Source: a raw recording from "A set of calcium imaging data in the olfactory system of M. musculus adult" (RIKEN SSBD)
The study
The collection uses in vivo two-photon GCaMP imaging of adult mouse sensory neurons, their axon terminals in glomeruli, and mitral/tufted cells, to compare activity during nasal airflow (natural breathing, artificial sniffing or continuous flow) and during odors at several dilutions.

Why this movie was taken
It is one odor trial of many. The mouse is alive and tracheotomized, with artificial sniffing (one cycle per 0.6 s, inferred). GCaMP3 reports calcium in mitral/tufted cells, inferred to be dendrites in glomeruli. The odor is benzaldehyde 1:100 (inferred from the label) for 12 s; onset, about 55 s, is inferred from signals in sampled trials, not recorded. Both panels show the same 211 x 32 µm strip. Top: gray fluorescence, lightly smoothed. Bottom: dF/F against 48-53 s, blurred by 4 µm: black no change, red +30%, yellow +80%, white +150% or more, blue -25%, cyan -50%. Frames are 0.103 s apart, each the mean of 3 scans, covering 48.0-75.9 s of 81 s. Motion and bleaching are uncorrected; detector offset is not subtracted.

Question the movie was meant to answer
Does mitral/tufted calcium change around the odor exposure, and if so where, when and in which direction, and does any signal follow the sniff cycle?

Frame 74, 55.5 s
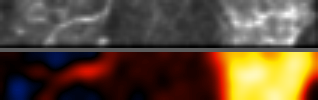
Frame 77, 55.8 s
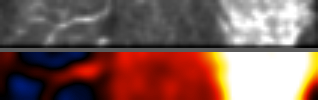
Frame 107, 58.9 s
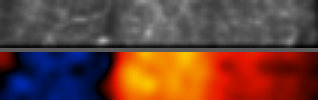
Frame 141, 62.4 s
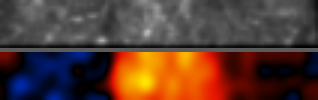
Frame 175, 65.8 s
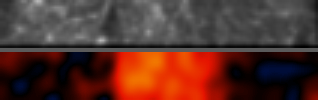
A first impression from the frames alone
The strongest responder shuts off within seconds of odor and then misses the odor-end rebound. Shown: the far tuft goes from near baseline (55.3 s) to above 150% (55.6 s), falls steeply after 56.8 s, and is within 10% of baseline by 60.0 s while odor should last to about 67 s. It stays near zero when the mesh, middle and extreme far end all rise near 67-68 s. Inference: sensory adaptation, receptor-neuron depolarization block or presynaptic inhibition ends the drive. The missing rebound argues against an easily reversible block or a strong hyperpolarizing clamp and leaves slow adaptation as the simplest reading. An identity code carried only by the first few sniffs would matter for odor coding.

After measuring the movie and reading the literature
Strongest smell responder falls silent while odor continues
In four of four trials on one patch of one mouse's smell-relay area, the cluster that responds first and most strongly to an almond-like odor shuts down within about four seconds while its neighbor keeps following each artificial sniff, and it stays unusually quiet for several seconds after the odor ends.

The tests that would settle the cause cannot be run: there is no sensory-terminal or glutamate signal, no other dilution, no second pulse and no stimulus trace. What follows describes one glomerulus in one field, in 4 of 4 trials.

The far glomerulus responds first and most strongly, then stops long before the odor ends. In the main movie it crosses +20% at 55.38 s, reaches at least +293% at 56.1 s, falls to half by 57.63 s and is below 10% by 60.81 s. The odor is still effective, because the neighboring middle glomerulus follows the sniffs with 14-16% amplitude until about 67 s in 4 of 4 trials. At the inferred odor end the middle and left regions jump by 24 to 49 points, while the far tuft changes by -5.6 to +0.8. The observation is confirmed. Far-end image shifts are under one pixel and no frames repeat. Averaging and smoothing are the same before and after the odor; clipping only understates the peak.

The tuft also flickers less. Excursions above 5% occur in 2 to 11 of 66 frames before odor and in none during late odor or the next seven seconds, in 4 of 4 trials. At a 3% threshold a few remain, and in the main movie the detection test is weak (37 of 60 injected events found, against 56-60 in the others), so this is a reduction, not a proven abolition.

Activity returns 19.88-19.97 s after onset in 4 of 4 trials, with a second bump one sniff later in 3 of 4. Such exact timing suggests a scheduled airflow event or a sniff-locked response. It should not be read as spontaneous recovery. The clip ends there.

By inference, the likeliest account is lost sensory drive through receptor-neuron adaptation or depolarization-induced silencing (about 55%). Glutamate imaging shows concentration-dependent adaptation of the most strongly driven glomeruli (PMC8059884). Silencing within the bulb (about 35%) is not excluded: output can adapt while input is stable (PMC8474650), and the left mesh is suppressed in these same trials. A decaying odor pulse is unlikely as the sole cause.

The first reader's argument that a missing rebound favors adaptation over block does not hold, since a silencing that outlasts the odor gives no prompt rebound either. A code carried by the first few sniffs was not tested.

The source paper was not found, though the file label suggests these traces may be plotted. Fast adaptation of the strongest glomerulus is already known. What remains as new is the reduced spontaneous activity after the odor, in one glomerulus, with a probable near precedent that could not be opened (Lecoq 2009).

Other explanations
1. Silencing within the bulb (presynaptic GABA-B or dopamine, feed-forward inhibition, mitral/tufted after-hyperpolarization), about 35%. For: output-specific adaptation is published (PMC8474650); left mesh falls 11-17% from 57 s. Against: suppressed calcium usually comes with suppressed glutamate (PMC8059884); the left mesh is released at odor end while the tuft is not. Not excluded.
2. Decaying odor pulse as sole cause, about 5%. Against: middle glomerulus keeps 14-16% sniff amplitude to about 67 s in 4 of 4. No odor trace was recorded.
3. Motion, defocus, bleaching, clipping, averaging or excerpting, about 3% for the shut-off. Far-end shifts are under 1 px, pattern correlation 0.86-0.97. Three-scan averaging and smoothing apply equally before and after odor; clipping only lowers the peak; offset not being subtracted only compresses dF/F. Excerpting matters for the recovery, which is cut off at 75.9 s.
4. Recovery at about 20 s is a scheduled rig event (airflow or valve) or a sniff-locked response to one, not spontaneous recovery. Now favored or at least equal: two bumps about one sniff apart at 19.9 and 20.5 s, at the same delay within 0.1 s. Against: no consistent simultaneous change in the left mesh (-7.6, -2.4, -1.5, +8.5) or middle (+3 to +5). The middle does drop about 10 points at the end of the clip in 2 of 4 trials.

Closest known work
Nearest opened: PMC8059884 (Moran 2021; passages). Same: with rising concentration the most sensitive or strongly driven glomeruli adapt strongly while others continue or grow; calcium matches glutamate. Differs: 2-4 s odors; seconds-long loss of spontaneous activity was not seen in the passages read. What is left as new is only that detail, in one glomerulus.
- PMC8474650 (Storace and Cohen 2021; passages): output adapts to repeated pulses, input stable. Differs: repeated pulses, bulbar locus.
- PMC4585128 (Ogg 2015; passages): 30 s odor depresses later responses for minutes, assigned to the periphery. Differs: wide-field, tested afterwards.
- PMC7198493 (Nakashima 2020; passages): OMP-null receptor neurons burst then fall silent. Differs: slices, knockout.
- PMC12236928 (passages): early glomeruli carry identity, late ones are suppressed. Differs: here the earliest one fails over seconds.
- PMC6666444 (Lecoq 2009): could not be opened; title known from a citation; probably the nearest precedent.

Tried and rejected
Measurements that went against the reading:
- My earlier wording that spontaneous activity was 'abolished' is withdrawn: at a 3% threshold 0-3 frames remain per window, and in main an injected event is missed in 23 of 60 placements.
- 'Abrupt spontaneous restart' is withdrawn: bumps at 19.88-19.97 and 20.45-20.50 s suggest a scheduled or sniff-locked event. One trial (Fig5-S5_Bz_FOV1_17) has an earlier 6.8-point bump at 74.44 s.
- Residual half-to-half correlation remains 0.22-0.46; bleed-through or residual activity is possible.
- Two of four trials (16 and 17) fall below baseline, to about -15% and -8%; two do not.
Rejected: duplicate frames, image shift as cause, residual 1.66 Hz power as odor drive (equal after odor). Whole-strip registration mostly gave false shifts of about 109 px because the response changes the picture, so only regional registration was used.

